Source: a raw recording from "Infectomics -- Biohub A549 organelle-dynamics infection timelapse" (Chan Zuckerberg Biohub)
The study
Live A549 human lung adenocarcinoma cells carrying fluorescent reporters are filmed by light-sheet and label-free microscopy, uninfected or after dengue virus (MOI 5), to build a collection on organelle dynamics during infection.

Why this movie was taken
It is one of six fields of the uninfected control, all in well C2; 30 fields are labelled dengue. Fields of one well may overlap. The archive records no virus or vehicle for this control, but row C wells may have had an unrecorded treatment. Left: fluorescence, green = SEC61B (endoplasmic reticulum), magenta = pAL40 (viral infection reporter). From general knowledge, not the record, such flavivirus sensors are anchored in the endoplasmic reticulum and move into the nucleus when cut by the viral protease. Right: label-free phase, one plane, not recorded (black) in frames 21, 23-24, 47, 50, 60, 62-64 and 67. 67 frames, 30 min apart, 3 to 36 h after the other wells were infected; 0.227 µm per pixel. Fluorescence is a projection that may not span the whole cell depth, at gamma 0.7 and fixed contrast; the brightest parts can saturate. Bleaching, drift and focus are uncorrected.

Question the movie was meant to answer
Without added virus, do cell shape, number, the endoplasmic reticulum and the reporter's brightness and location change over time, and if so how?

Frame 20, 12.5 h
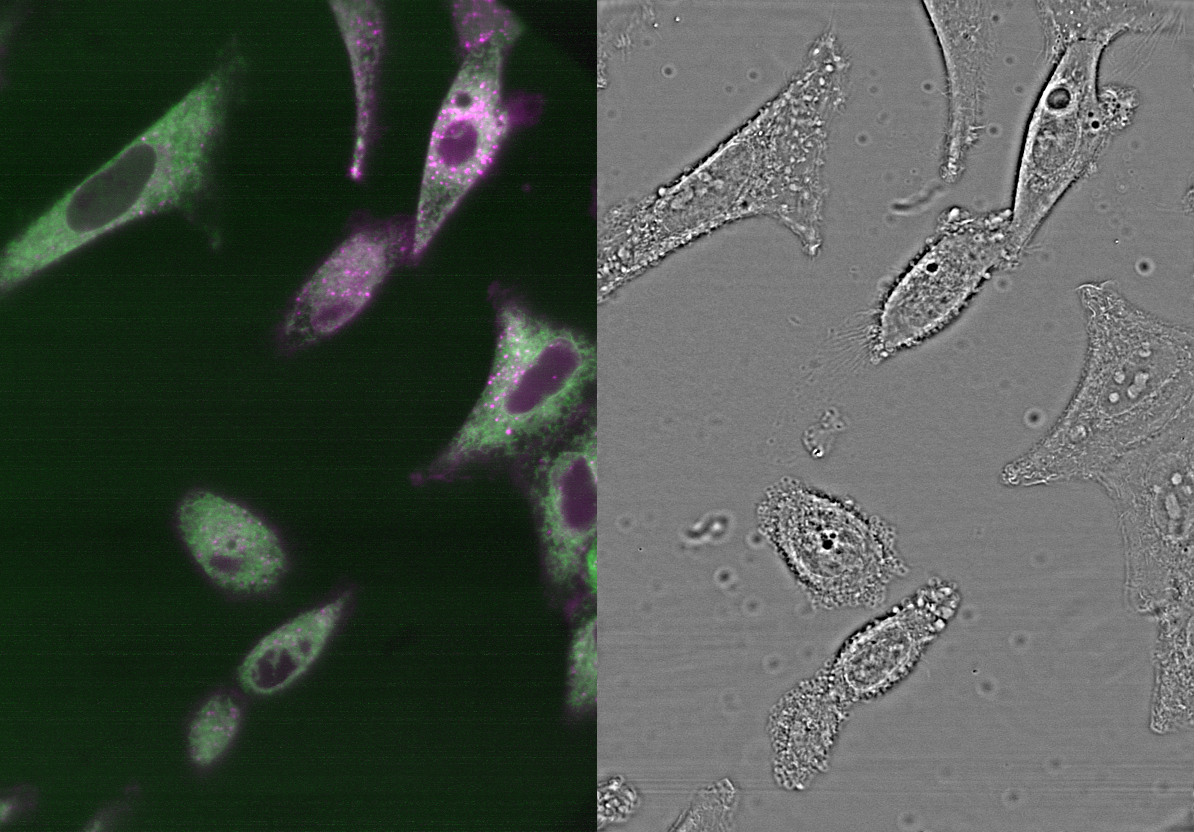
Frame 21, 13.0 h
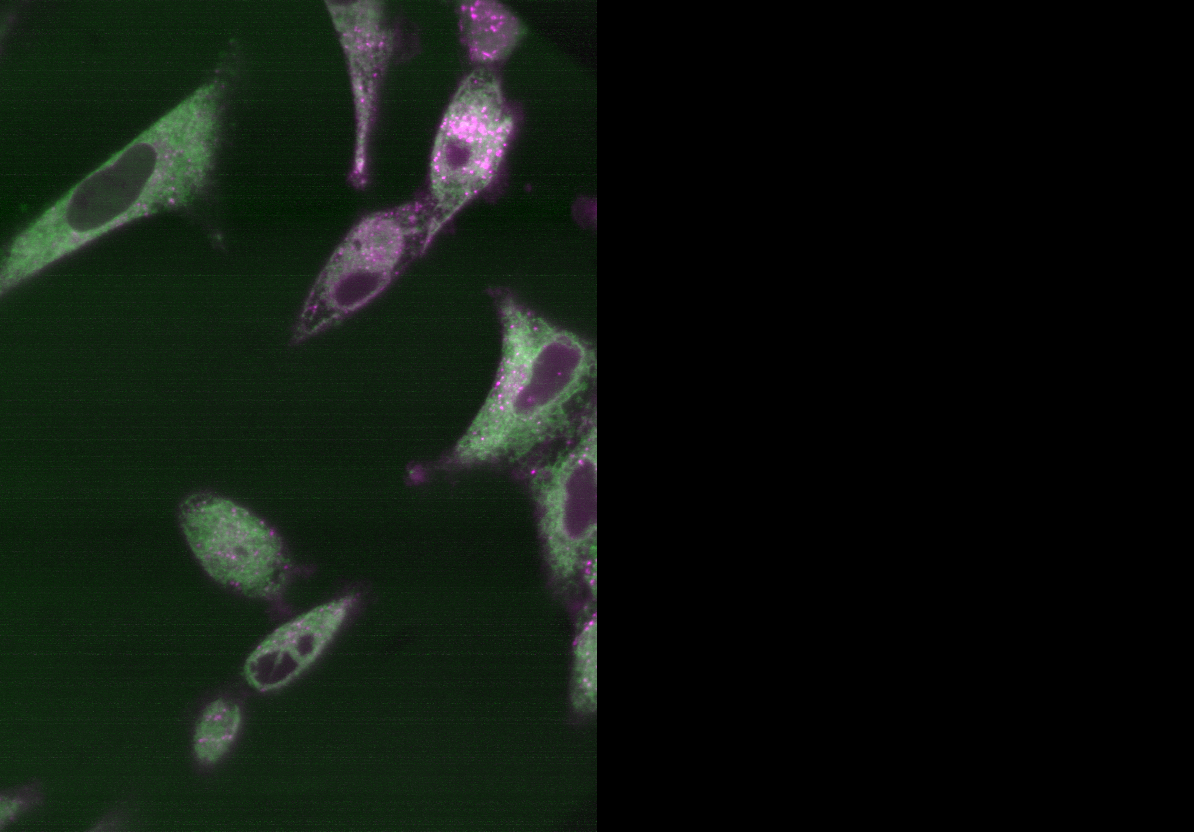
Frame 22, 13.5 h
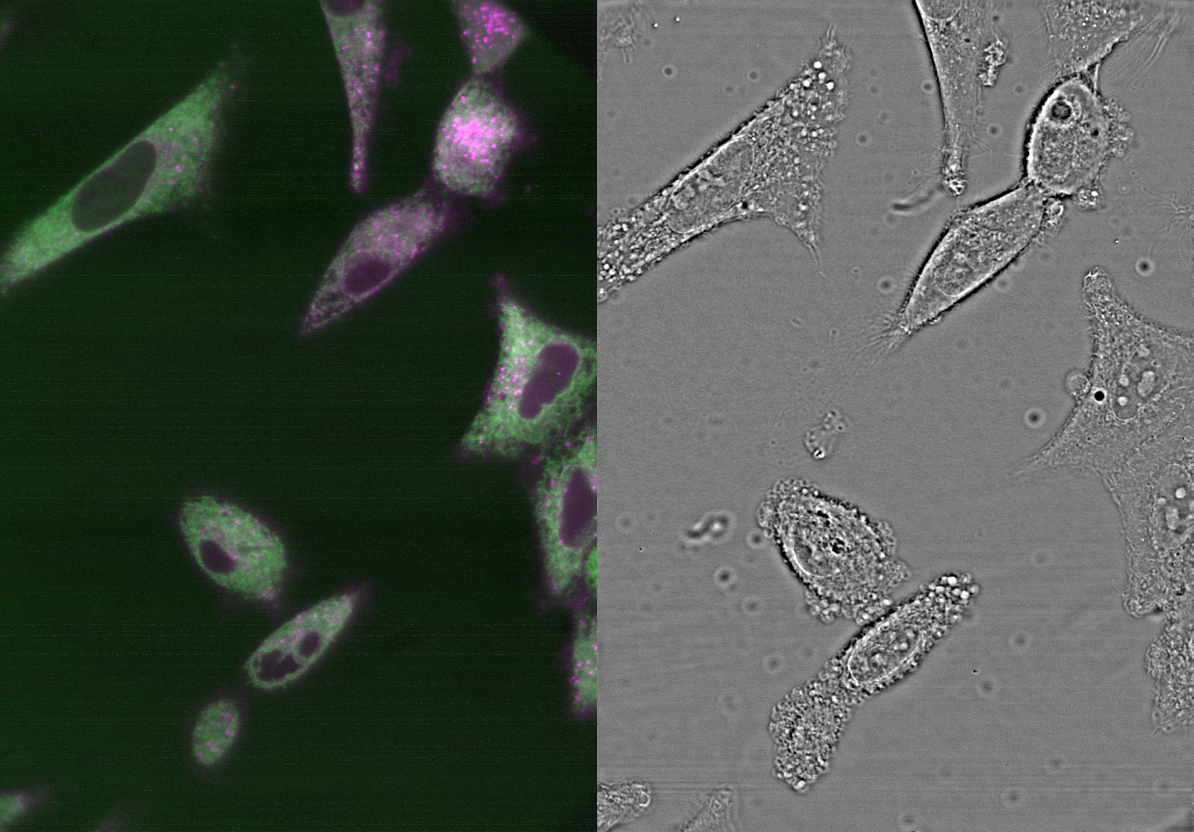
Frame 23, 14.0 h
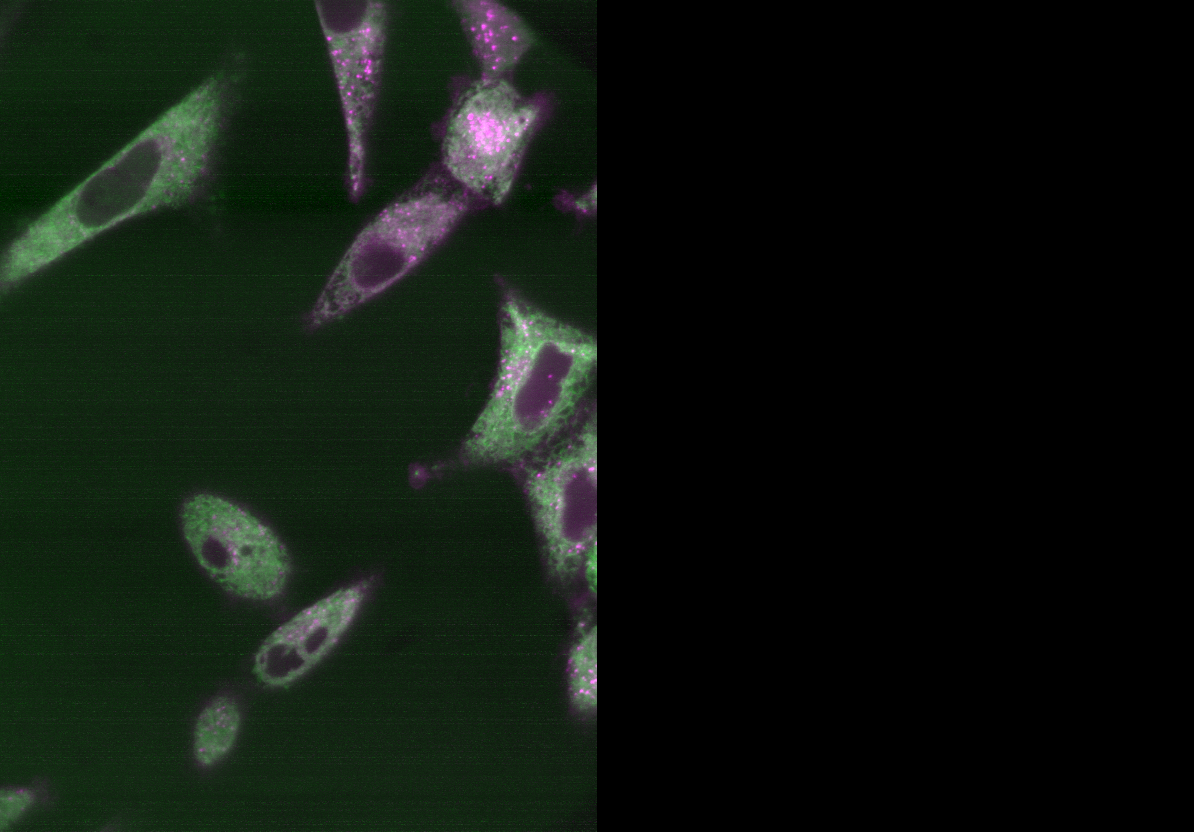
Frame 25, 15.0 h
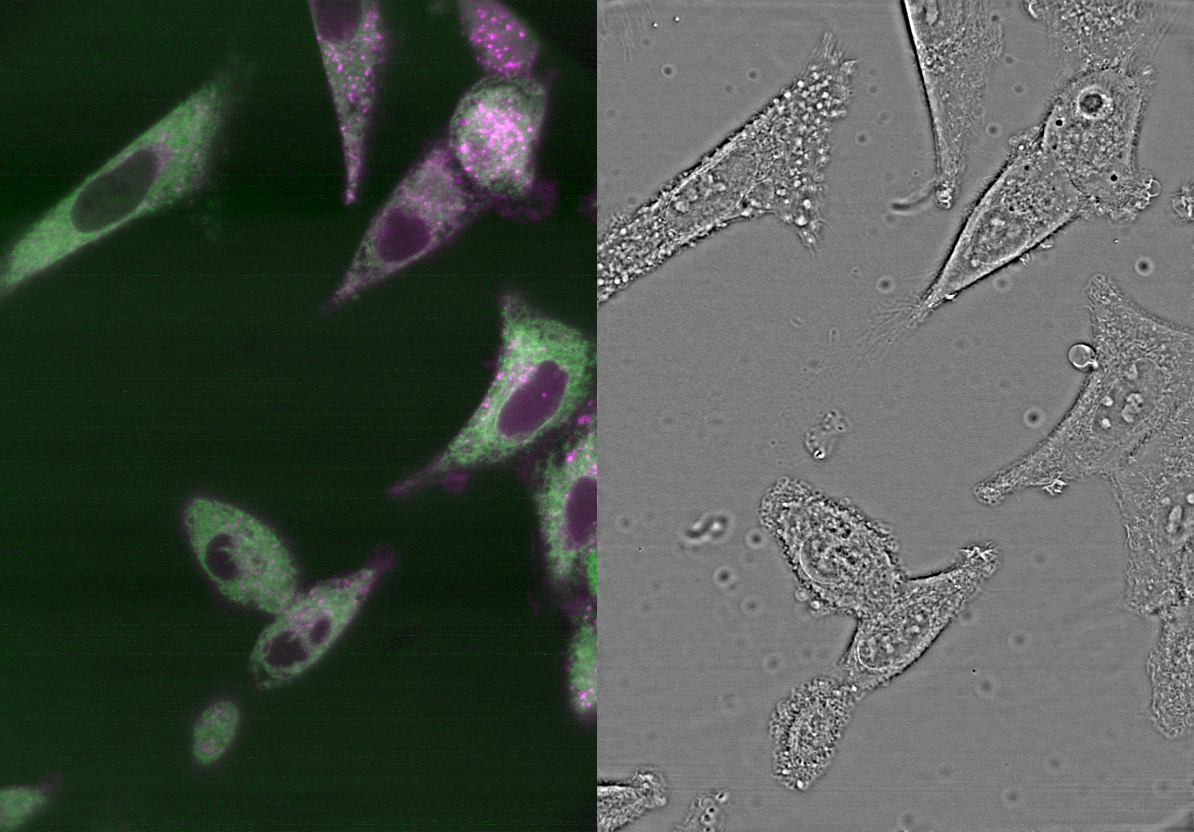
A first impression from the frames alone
Unequal sisters: one keeps a two-compartment nucleus, the other stays small and loses reporter, possibly as a cell with little or no nucleus. Frames show the upper daughter with a nucleus split by SEC61B-bearing membrane from about 12.5 h to the end, becoming a sharp straight septum with nucleoli on both sides in phase. Its sister stays small at its tail for about 25 h, never shows a clearly resolved interphase nucleus, and loses almost all pAL40 and most SEC61B. Established: an enucleated cytoplast cannot replace its mRNA and fades. Inference: misplaced cleavage or failed chromosome segregation may have given both nuclear masses to one sister. Deep lobulation plus a sister lying outside the projected depth is the simpler rival.

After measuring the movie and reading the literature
A fading daughter cell with no visible nucleus
In one of six lung cancer cell divisions followed, one daughter had a nucleus split into two compartments while its sister showed no clear nucleus and lost nearly all its fluorescent proteins, but whether that sister truly lacked DNA was not tested.

No test of DNA, depth or anaphase was possible, so the claim stays narrow: in 1 of 6 divisions followed, one sister lacked a visible nucleus and faded; the other had a two-compartment nucleus.

A spindle-shaped A549 cell rounds at 10.5 h and is cleaved by 11 h. Only the upper daughter then shows a nuclear region; the lower blebs heavily. This asymmetry is not diagnostic: division B looks similar at exit. The off-centre dark zone before cleavage (0.31 radii) barely exceeds other mitoses (0.09-0.25, plus one unreliable 0.66).

The upper daughter's nuclear region becomes two compartments with a straight septum and nucleoli on both sides. Their summed area equalled the mother's at first (86-105 against 73-105 µm²) and exceeded it only from frame 39 (138-151 µm²). Both chromosome sets in one cell would fit, but growth, or one lobed nucleus, could do the same.

The lower daughter spreads to 323 µm², so it is not tiny. In 27 viewed frames it shows no clear void, rim or nucleoli, though from about frame 57 the faint signal can look ring-like. From frame 18 to 52 SEC61B falls 8.9-fold and pAL40 12-fold (half-lives 5.7 and 4.5 h; sister 63 and 13 h). The sister also dimmed over frames 18-34 (12.0 and 7.5 h), so part of the early loss is shared; normalised half-lives are 6.3 and 6.9 h. The overlapping field shows the same cell fading alike.

The projection could have produced the missing nucleus: three other void-less sisters stayed bright, and another revealed its nucleus on spreading. These controls were followed later and two for shorter times, and the division B masks were unstable. The distinction rests on the combination of no visible nucleus with loss of both reporters in a cell that stays attached.

The best reading, about 60%, is a daughter without a working nucleus. That cells without transcription lose short-lived proteins is established knowledge; that this caused the fading is inference. A sick sister with a hidden nucleus, about 30%, or a very small one, remains open. Why the division was unequal is untested, and row C may have had an unrecorded treatment.

The record has no paper. The nearest paper opened, PMC2289843, reports unequal segregation in multipolar mitoses, without an anucleate daughter in the passages read. Anucleate daughters are, from memory, a known outcome of failed division, so this is a single candidate example. The archive's 3D phase volume and virtual nuclear stain could help test it.

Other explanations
1) Lower sister has a nucleus hidden by the projection and is sick or has stopped making protein: about 30%. For: void-less sisters are common here, and one in division E revealed its nucleus on spreading; division B shows the same asymmetry at exit. Against: those followed stayed bright, and this sister had a wide footprint for hours without a resolved nucleus. Its thickness was not measured.
2) Small nucleus or micronucleus with a few chromosomes: about 10%, overlapping with the best reading; cannot be excluded.
3) Still one cell with an open lobe: under 5%. Phase shows contact throughout; ER signal in the gap is near background and the lobe fades beside a bright sister. A thin bridge outside the projected depth cannot be excluded.
4) Bleaching, shadow or focus alone: unlikely. Some early loss is shared with the sister, but the later 3.4-3.6 fold loss (frames 34-52) is not, and the overlapping field agrees.
5) Upper nucleus merely lobed: quite possible by itself; lobed or septated nuclei are common in this well, and area is not DNA content.

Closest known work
Nearest opened: PMC2289843 (by keyword): multipolar mitoses in cancer cells, daughters often lacking all copies of a chromosome. Same: grossly unequal segregation. Differs: multipolar, scored per chromosome; no anucleate daughter in the passages read. Left as new, if the reading holds: one apparently two-way division with a fading nucleus-free sister followed for 25 h.
PMC9957731 (by keyword): polyploid giant cancer cells, asymmetric mitosis giving unequal nuclei; the smaller product has a nucleus.
PMC4274116 (by keyword, a check, no match): unequal mass partition in cytokinesis.
PMC1853238 (by keyword, a check, no match): Plk1 inhibition, spindle elongation and cytokinesis.
PMC8065111 (by keyword, a check, no match): polar actin and cytokinesis.
PMC12341899 (by keyword): enucleated Amoeba proteus can live up to 2 weeks; a very different cell.
PMC7500557 (abstract; keyword check, a check, no match): mechanically enucleated cytoplasts.
From memory, untested: anillin loss or monopolar cytokinesis can yield an anucleate sister.

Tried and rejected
Automatic void segmentation lost compartments; replaced by radial contours from hand-placed seeds, which clip on internal membrane and failed for one daughter of division D, so there is no normal daughter-to-mother ratio. One division D daughter alone measured 85-107 µm² against a clipped mother of 101-144, so nuclear area separates one genome from two poorly. First fluorescence segmentation lost the faint sister; replaced by a fixed ellipse with local background and empty patches (-5.7 to +1.4). The late half-life fit in a check includes near-background points and is not used. The upper-left reference cell dies in the movie and its pAL40 half-life was already 13.6 h, so it is not used for correction. The frame 16 offset is dropped as evidence.

PROJECTION AND EXCERPTING. The fluorescence projection can hide a nucleus, as it does in other cells here, so it could have produced the missing void, and also a false gap between the sisters. Phase is one plane. A cell sinking below the projected slab could contribute to fading. At 30 min steps anaphase was not seen. Grey levels were linearised by inverting gamma 0.7 only.

